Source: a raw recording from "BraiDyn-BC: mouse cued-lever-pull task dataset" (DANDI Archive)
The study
Water-restricted, head-fixed mice learn over 15 sessions to pull a lever with the right forelimb within 1 s of a tone and hold it for water, while calcium activity is imaged across the dorsal cortex.

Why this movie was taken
One of many routine recordings made to relate cortex-wide activity to movement and learning; not chosen for its content. Male VGluT1-Cre::Ai162 mouse VG1-GC#105, awake, training day 8. GCaMP6s in excitatory neurons is seen through the intact skull (population signal, not single cells). Olfactory bulbs top, visual cortex bottom, left hemisphere left. Left panel: blue-excited fluorescence, fixed contrast. Right panel: blue minus violet dF/F against each pixel's 25th percentile in the clip, -7.1% (black) to +38.8% (white); some vessel signal may remain. Excerpt 0 to 59.4 s, 199 frames, about 0.3 s each (9 raw frames averaged). No scale. Tones (0.2 s): 3.8, 11.4, 21.6, 35.3 s (successful pull); 17.2, 53.7 s (pull too short); 27.6, 58.6 s (missed). Water: 4.4, 12.0, 22.3, 35.9 s. Lever also pulled outside trials, e.g. 30.7-31.6, 40.3-41.4, 44.8-45.6, 49.2-50.1 s. Licks accompany many pulls; some occur without one, e.g. 26.4-27.4, 56.7-57.5 s.

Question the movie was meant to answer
Does activity across the dorsal cortex change around tones, pulls, licks and water, and if so where and when?

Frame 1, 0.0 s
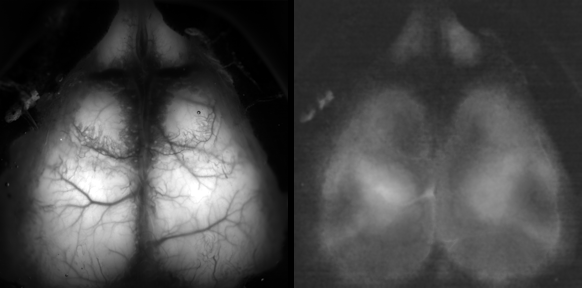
The dorsal cortex of an awake mouse works here as a set of linked areas: frontal motor cortex behind the olfactory bulbs, limb, trunk and whisker somatosensory cortex in the middle, visual cortex at the back, and retrosplenial cortex along the midline. Excitatory neurons carry GCaMP6s, which brightens when spikes and synaptic input let calcium in. It rises within tens to hundreds of milliseconds and fades more slowly, so each patch reports pooled activity of many cell bodies and their processes. Blood absorbs the light, which is why vessels branch darkly across the fluorescence image. The task asks how a tone is turned into a right-forelimb pull, which should engage left sensorimotor cortex in particular, and how licking and water add to that.

No tone has sounded yet, but the animal is already acting: a brief lever pull (0.0-0.3 s) and a lick contact are recorded at this moment. Activity is raised on both sides in central-to-posterior somatosensory and neighbouring parietal cortex, more on the left (peak about 26% against 19%), while medial frontal and visual areas are lower. The left bias fits commands to, and touch and posture feedback from, the right paw; the roughly mirrored remainder fits callosal and shared thalamic drive or whole-body movement. The right olfactory bulb is also raised, perhaps with sniffing. The thin branching signal at the midline follows vessels, so it is probably residual blood signal rather than neuronal firing.

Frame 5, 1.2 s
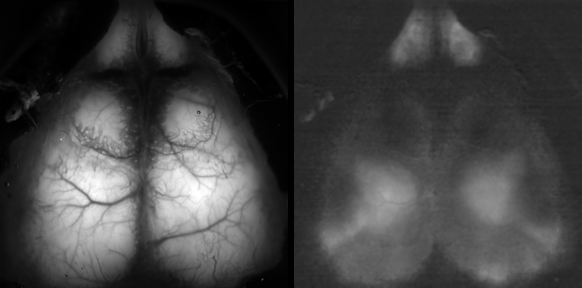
Cortical activity is reorganizing after the brief pull and lick at the start: frontal motor and lateral somatosensory cortex quiet down while a posterior parietal network stays engaged, with no tone yet. The frontal decline comes mostly between 0.6 and 1.2 s and is nearly symmetrical. A fall over several hundred milliseconds is about what GCaMP6s clearance allows once firing drops, so excitatory drive probably fell soon after the lever was released at 0.3 s. The medial somatosensory-parietal patches persist, probably with continuing body movement, and from 0.6 s a band strengthens toward the back and side, between whisker cortex and the front edge of visual cortex, probably through higher visual areas. The left-sided bias of that patch has narrowed. A small focus also persists at the back of right visual cortex from 0.3 s.

The olfactory bulbs follow a different course: after a slight dip, both rise from 0.6 s as frontal cortex falls. VGluT1-expressing mitral and tufted cells are likely contributors, perhaps driven by a change in sniffing, though breathing was not reported. The midline vessel signal fades within 0.3 s, supporting a vascular residue.

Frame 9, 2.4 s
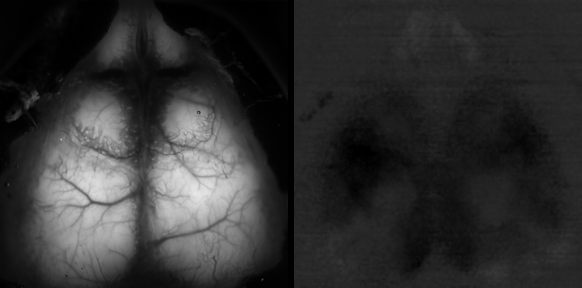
The parietal-somatosensory episode ends as the animal stops moving, and by 2.4 s the dorsal cortex has entered a widespread low-activity state, still before the first tone. Body movement was 1.8 times the session average over the first 2 s and then drops to 0.2, so lost movement commands and body feedback are the likeliest cause. The posterior network holds through 1.5 s while frontal motor cortex dips further, then falls on both sides over about 0.9 s. That pace fits GCaMP6s clearing calcium after firing has dropped, so the decline in spiking was probably quicker. The bulbs fade alongside, perhaps because sniffing or arousal changed.

The shutdown is not uniform. Small paired patches in lateral frontal motor cortex rise at 1.8 s as the posterior network declines, then fade by 2.4 s. This could be a brief spontaneous motor-network event or a small unlisted face movement.

Lateral sensorimotor cortex, lowest on the left, and medial retrosplenial cortex finish below their reference level. That level is only a 25th percentile, so this means relative quiet, not proven inhibition; incompletely corrected blood-volume changes may deepen it.

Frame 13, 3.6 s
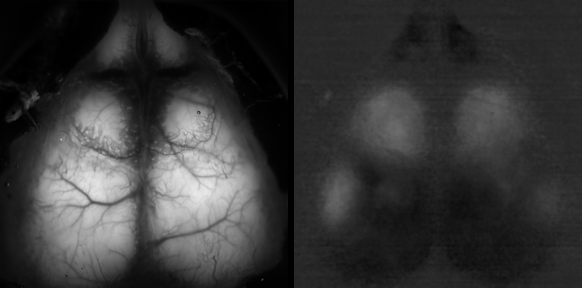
The cortex leaves its quiet state through a frontal motor episode that begins before the tone at 3.8 s, so the tone cannot have started it. Weak paired patches in lateral frontal cortex appear at 2.7 s, and by 3.0 s much of frontal motor cortex on both sides is active at about 10%. It stays active through 3.6 s, strongest more medially and posteriorly on the left. Sustained GCaMP6s signal suggests continued firing, though slow calcium clearance contributes. The body is nearly still over 2-4 s (movement 0.2 of the session average) and the lever is not moved, so this is not a whole-body movement signal.

Sensory areas join in sequence: left medial somatosensory cortex, probably hindlimb or trunk, peaks at 3.0 s. Lateral patches then appear at 3.3 s and persist mainly on the left. The left one overlaps the front and outer part of the area that right-whisker stimulation drives in this mouse under anaesthesia, so it is probably whisker or neighbouring face cortex. Whisking or small face movements, or anticipation of a trial, could produce this pattern in a still animal; neither is recorded.

Visual and retrosplenial cortex dip, deepest at 3.3 s, so this is not uniform arousal. The bulbs are below reference while frontal cortex is high, weakening the shared-arousal explanation for their earlier fading.

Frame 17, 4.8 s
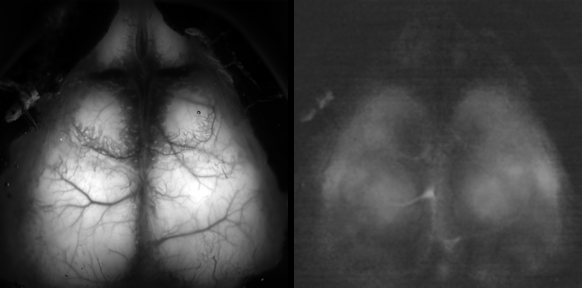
The tone and successful pull coincide with a rapid shift from frontal motor activity to a broad sensorimotor state on both sides. Frontal cortex was already active, and by 3.9 s it has risen only slightly further. By 4.2 s, with the lever moving from 4.0 s and the first lick at 4.2 s, activity has spread through lateral and central somatosensory cortex, with a weaker rise in visual and retrosplenial cortex. Sound, movement commands, tongue, limb and whisker feedback and arousal probably all contribute. The spread mostly precedes water at 4.4 s, so reward delivery cannot account for its onset.

Around water delivery the balance moves backward: medial frontal signal declines, while paired posterior somatosensory-parietal patches stand out by 4.8 s. Right lateral cortex, in front of whisker cortex and so probably orofacial, is strongest at 4.5 s; licking could contribute. The expected left dominance for a right-forelimb pull is not apparent, perhaps because whole-body movement, again well above average, masks it. The bulbs recover from their dip.

Midline vessel signal sharpens from 4.5 s, probably blood-volume residue rather than firing.

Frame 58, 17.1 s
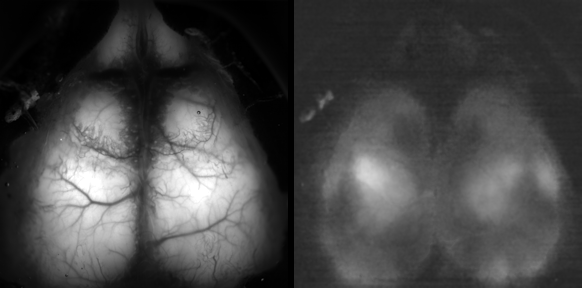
Left sensorimotor cortex has become strongly and asymmetrically active during a lick bout (16.5-17.1 s) without a lever pull, just before the 17.2 s tone. The focus, about 30% against 18% on the right, lies in front of and lateral to the paired trunk or hindlimb patches, probably in forelimb somatosensory cortex. Its bias is visible at 16.5 s, so the tone did not start it. A right-paw adjustment during licking is the likeliest guess.

A similar left focus appeared at 8.4-9.6 s (about 22% against 13%), after a brief uncued pull at 8.2 s and licks, so neither tone nor water is needed for it.

The 11.4 s trial starts differently from the first. Cortex is at a trough with frontal signal about 4% below reference at tone onset; frontal and lateral cortex rise only by 11.7 s, with the pull at 11.6 s. The state after water then resembles the first reward: active frontal and right lateral cortex. By 12.9 s frontal cortex had quieted while posterior somatosensory-parietal cortex persisted and the bulbs rose, peaking around 13.5-14.1 s, perhaps through sniffing. All but posterior visual cortex fell by 15.9 s.

Somatosensory highs match moving periods (4-6, 8-10, 12-14 s) and the troughs still ones, so the recurring states are largely movement states. The midline vessel signal again accompanies the active phase and fades, supporting a blood residue.

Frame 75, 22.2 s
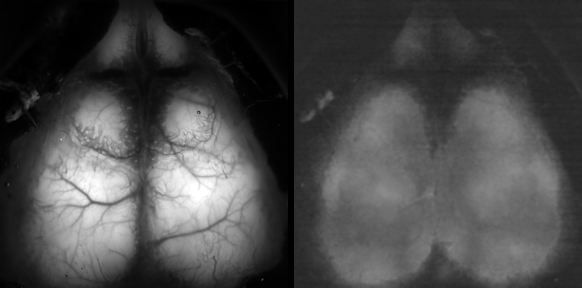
The trial with the failed pull brings the largest cortical response so far, so water is not needed for cortex-wide recruitment. Most of it precedes the recorded pull at 18.1 s: activity is widespread by 17.4 s, within about 0.3 s of the tone, and strong by 17.7 s, on top of the licking episode already under way. The left focus moves back from probable forelimb cortex into the area that right-whisker stimulation drives in this mouse, where signal climbs from about 8% at 17.1 s to at least 35% at 18.3 s, against about 20% on the right. Right-whisker movement or contact is therefore a likely contributor, with strong body movement and perhaps the sound. The neighbouring band along the front of visual cortex and the bulbs take part too, and they stay active at 18.9 s while lateral frontal cortex quiets.

By 19.8 s lateral frontal and anterior somatosensory cortex fall below reference on both sides, a rebound quiet that delayed blood-volume change may deepen. The bulbs fade more slowly, as after water.

With the body almost still, frontal motor cortex then rises to about 13% at 20.7 s with lateral patches, dips and recovers by 21.3 s, before the 21.6 s tone. This suggests preparation, but the 11.4 s trial had no such rise. By 22.2 s, around the successful pull, activity is broad, moderate and nearly symmetrical, without strong left dominance.

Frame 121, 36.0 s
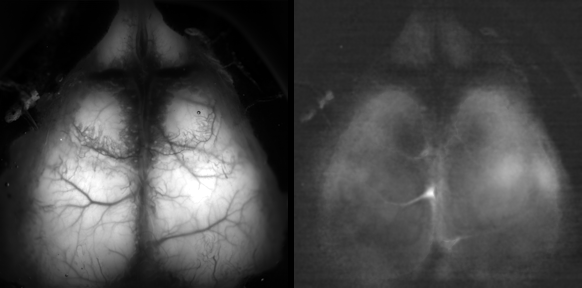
The cortex repeats its active-to-quiet cycle around licking and an uncued pull, so neither tone nor water is required. After the reward it falls below reference by 24.9-25.2 s. Activity restarts at 25.8-26.1 s in medial frontal and retrosplenial cortex, before licks at 26.4 s, and somatosensory cortex follows by 26.7 s. The missed tone at 27.6 s lands late in this episode: visual cortex and the bulbs rise by 27.9 s, but frontal cortex falls.

Frontal cortex returns at 30.3 s, shortly before the 30.7 s pull. Somatosensory-parietal patches are active on both sides at 31.2-31.8 s, slightly more on the left, then the bulbs peak near 32.4 s. Frontal cortex is deepest at 33.0 s and posterior cortex at 33.6 s, a front-to-back shutdown.

At 33.9 s frontal cortex (18%) and paired lateral, probably whisker or face, patches (13%) burst briefly with no pull, lick or tone and little body movement, fading within 0.3-0.6 s. Strong frontal activity at 35.4 s cannot be separated from the 35.3 s tone.

By 36.0 s the strongest activity is in right forelimb and orofacial cortex (about 24% against 13% on the left), ipsilateral to the pulling limb; the left paw, licking or posture probably contributes. Some bias precedes water at 35.9 s. Midline veins show nearly twice their earlier maximum, perhaps as bodily effort shifts venous blood.

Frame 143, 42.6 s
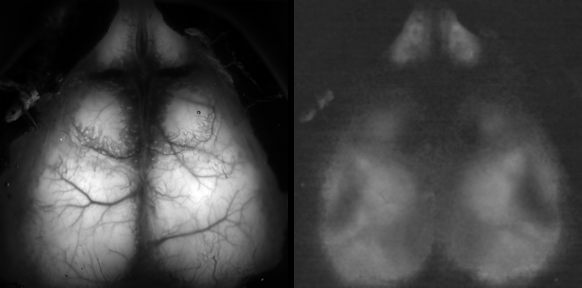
Right somatosensory cortex gives its strongest response of the clip so far during and just after the rewarded pull, then the cortex completes its cycle and enters a new one around the uncued pull at 40.3 s. From 36.3 to 36.9 s, with the lever still pulled, licks continuing and body movement above average, the right probable forelimb focus reaches about 35%, against 16% for the strongest left site. By 37.2 s the peak has moved back into right hindlimb or trunk cortex. The side is opposite to that expected for right-paw pulling, so left-paw bracing or posture is a likelier source than the pull itself.

Somatosensory activity lingers to 37.8 s while the bulbs rise. Frontal cortex is deepest below reference at 39.0 s and posterior cortex at 39.6 s, repeating the front-to-back shutdown. Frontal cortex is recovering by 39.6-39.9 s, so its turn upward precedes the pull. That could be self-initiated preparation or simply release from the quiet phase. By 40.2 s, as the pull begins, frontal, lateral and midline retrosplenial cortex are active.

Paired somatosensory patches then take over from 40.8 s, nearly symmetrical despite right-paw use. The bulbs rise by 41.4 s, as frontal signal fades. A lateral pocket at the front of whisker cortex is quietest near 41.4-42.0 s. By 42.6 s visual cortex has joined and the pocket partly fills, just after a brief pull at 42.5 s. Whisking may have paused and resumed; without whisker video this is a guess.

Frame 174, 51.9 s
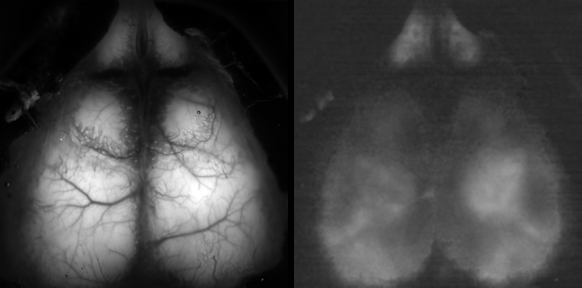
The cortex runs two quiet-to-active cycles around the uncued pulls at 44.8 and 49.2 s, and frontal motor cortex leads both by different times. At 44.1-44.4 s weak medial frontal and retrosplenial activity returns. At 44.7 s, as the first pull starts, frontal cortex jumps from about 3% to 23%, its strongest yet, and somatosensory cortex follows.

From a widespread trough at 47.1-47.4 s, frontal signal recovers on both sides by 47.7 s, about 1.5 s before the second pull, dips at 48.0 s, then climbs to about 19% at 49.2 s. Central somatosensory-parietal cortex stays below reference through 48.6 s, and body movement is low. So frontal activation is probably a preparatory or rebound state rather than a fixed-delay pull command.

Lateral, probably whisker or orofacial, cortex joins at 48.3-48.9 s, and activity is broad during the pull at 49.5 s. After release at 50.1 s, frontal signal fades while paired somatosensory patches, visual cortex (about 20% at 51.6 s) and the bulbs grow. This is the clip's strongest 2 s of body movement so far, so posture or stepping with both paws is a better source than the lever. The left lateral pocket falls to about reference by 51.3 s, perhaps as whisking stops. By 51.9 s somatosensory activity is stronger on the right, ipsilateral to the pulling limb, suggesting postural or left-paw feedback. Midline vessel signal peaks with the pull and fades while somatosensory signal grows, separating it from local firing.

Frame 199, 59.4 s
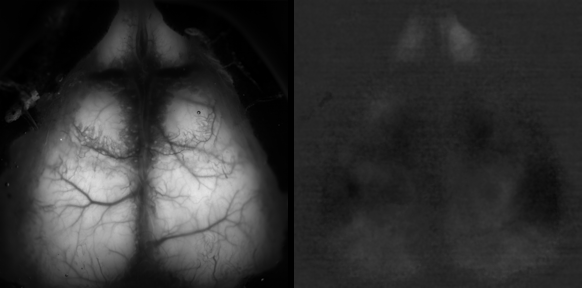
The cortex runs a full active-to-quiet cycle around a licking bout with no lever pull, so pulling is not required either. Before it, the 53.7 s tone and its too-short pull add little: frontal signal rises only from about 2% to 5% while paired somatosensory patches linger from the previous episode, far less than on the earlier failed trial. A further brief pull at 54.8 s is followed by left-biased activity at 55.2-55.5 s, which fades without reward.

By 56.4 s, before the listed licks at 56.7 s, frontal cortex returns with a left focus in probable forelimb cortex (14% against almost nothing on the right), while the bulbs sit slightly below reference. It grows to about 30% at 57.0 s. An unrecorded paw movement is a plausible cause, as guessed at 17.1 s, when licking also occurred without a pull. Activity is broad by 57.0 s, including right lateral, perhaps orofacial, cortex, and the right side has caught up by 57.6 s.

By 58.2 s the front has waned, while somatosensory-parietal cortex, the band in front of visual cortex and the bulbs are active. The missed tone at 58.6 s therefore arrives late in the cycle, like the miss at 27.6 s. Somatosensory activity has largely collapsed by 58.8 s. Lateral frontal cortex flickers up to about 10% on the left at 59.1 s, then is gone by 59.4 s, when lateral cortex falls below reference, most widely on the right, with the bulbs slowest to fade. The animal may have been disengaged, but two misses cannot show that this state caused them.

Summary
Excitatory neurons across this mouse's dorsal cortex switch repeatedly between shared quiet and active states, with GCaMP6s reporting pooled calcium in each area. Right somatosensory cortex shows about a dozen active episodes, 4.7 s apart on average. Somatosensory activity follows body movement closely (correlation about 0.85-0.9 in 2-s steps), so the cycle is mainly bouts of moving and stillness. Frontal motor cortex follows movement only weakly and often rises first, while the body is still (3.0-3.6, 20.7-21.3, 47.7 s). Somatosensory and parietal areas on both sides follow by about 0.3-0.6 s, probably driven by movement commands, touch and posture feedback, and arousal. The olfactory bulbs lag frontal cortex by about 1.2-1.5 s. Finally, signal falls to or below reference, in some cycles front to back (33.0-33.6, 39.0-39.6 s). These falls fit reduced firing plus slow calcium clearance, though imperfect blood correction may deepen them. The largest responses are on the left near 18 s, including whisker cortex, and on the right at 36-37 s during a rewarded pull. A left, probably forelimb, focus appeared at 8.4-9.6, 16.5-17.1 and 56.4-57.3 s, but most activity was bilateral.

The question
Partly answered. Cortical activity clearly changes around task events, but movement is the strongest recorded correlate and separate effects cannot be isolated. Around the first rewarded trial (3.9-4.8 s), activity spreads from frontal into somatosensory cortex with the pull and licks, mostly before water. The 17.2 s trial (mostly before its 18.1 s pull), uncued pulls (31.2-31.8, 44.7, 49.5 s) and lick-only episode (57.0 s) are also broad, so no single one of tone, pull or water is required. Frontal activity precedes the tones at 3.8, 17.2 and 21.6 s. At 11.4 s frontal cortex is below reference until the tone and rises with the pull by 11.7 s; at 35.4 s tone and frontal rise cannot be separated. Both missed tones arrive late in an active episode: no frontal rise follows at 27.6 s, and only a brief lateral one (59.1 s) after 58.6 s. The 53.7 s short-pull trial barely changes activity. Left dominance is not a reliable sign of right-paw pulling. Overlapping events, 0.3 s averaging and few trials prevent causal assignment; many aligned trials are needed.

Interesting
1. Frontal cortex turns on while the body is nearly still (3.0-3.6, 20.7, 33.9, 47.7 s), sometimes with lateral patches. It could be movement preparation, whisking, or release from the quiet phase. In another self-initiated lever task, motor cortex changes preceded movement by seconds [PMC9671502]. The dissociation is clear; its cause is not. Whisker and face video, and frontal silencing before the tone, could separate these.

2. The olfactory bulbs lag and often oppose frontal cortex: low at 3.6 s with frontal cortex high, strong at 42.6 s with it weaker, and still raised at 59.4 s. Sniffing after movement could explain this. The lag is clear across the clip, but opposition is not constant (18.0 s was shared). Respiration recording and naris occlusion would test the cause.

3. A lateral patch works apart from its neighbours: on the left it is active at 3.6 s, and on both sides at 33.9 s, while somatosensory cortex behind and medial to it is quiet; it is quiet at 13.5, 23.7 and 41.4 s amid active cortex. It overlaps the front and outer part of the area driven by right-whisker stimulation in this mouse under anaesthesia, so whisker or neighbouring face cortex is likely. Whisking state or local inhibition could separate them; this is a guess. Whisker video, mapping by single-whisker deflection and interneuron imaging would help.

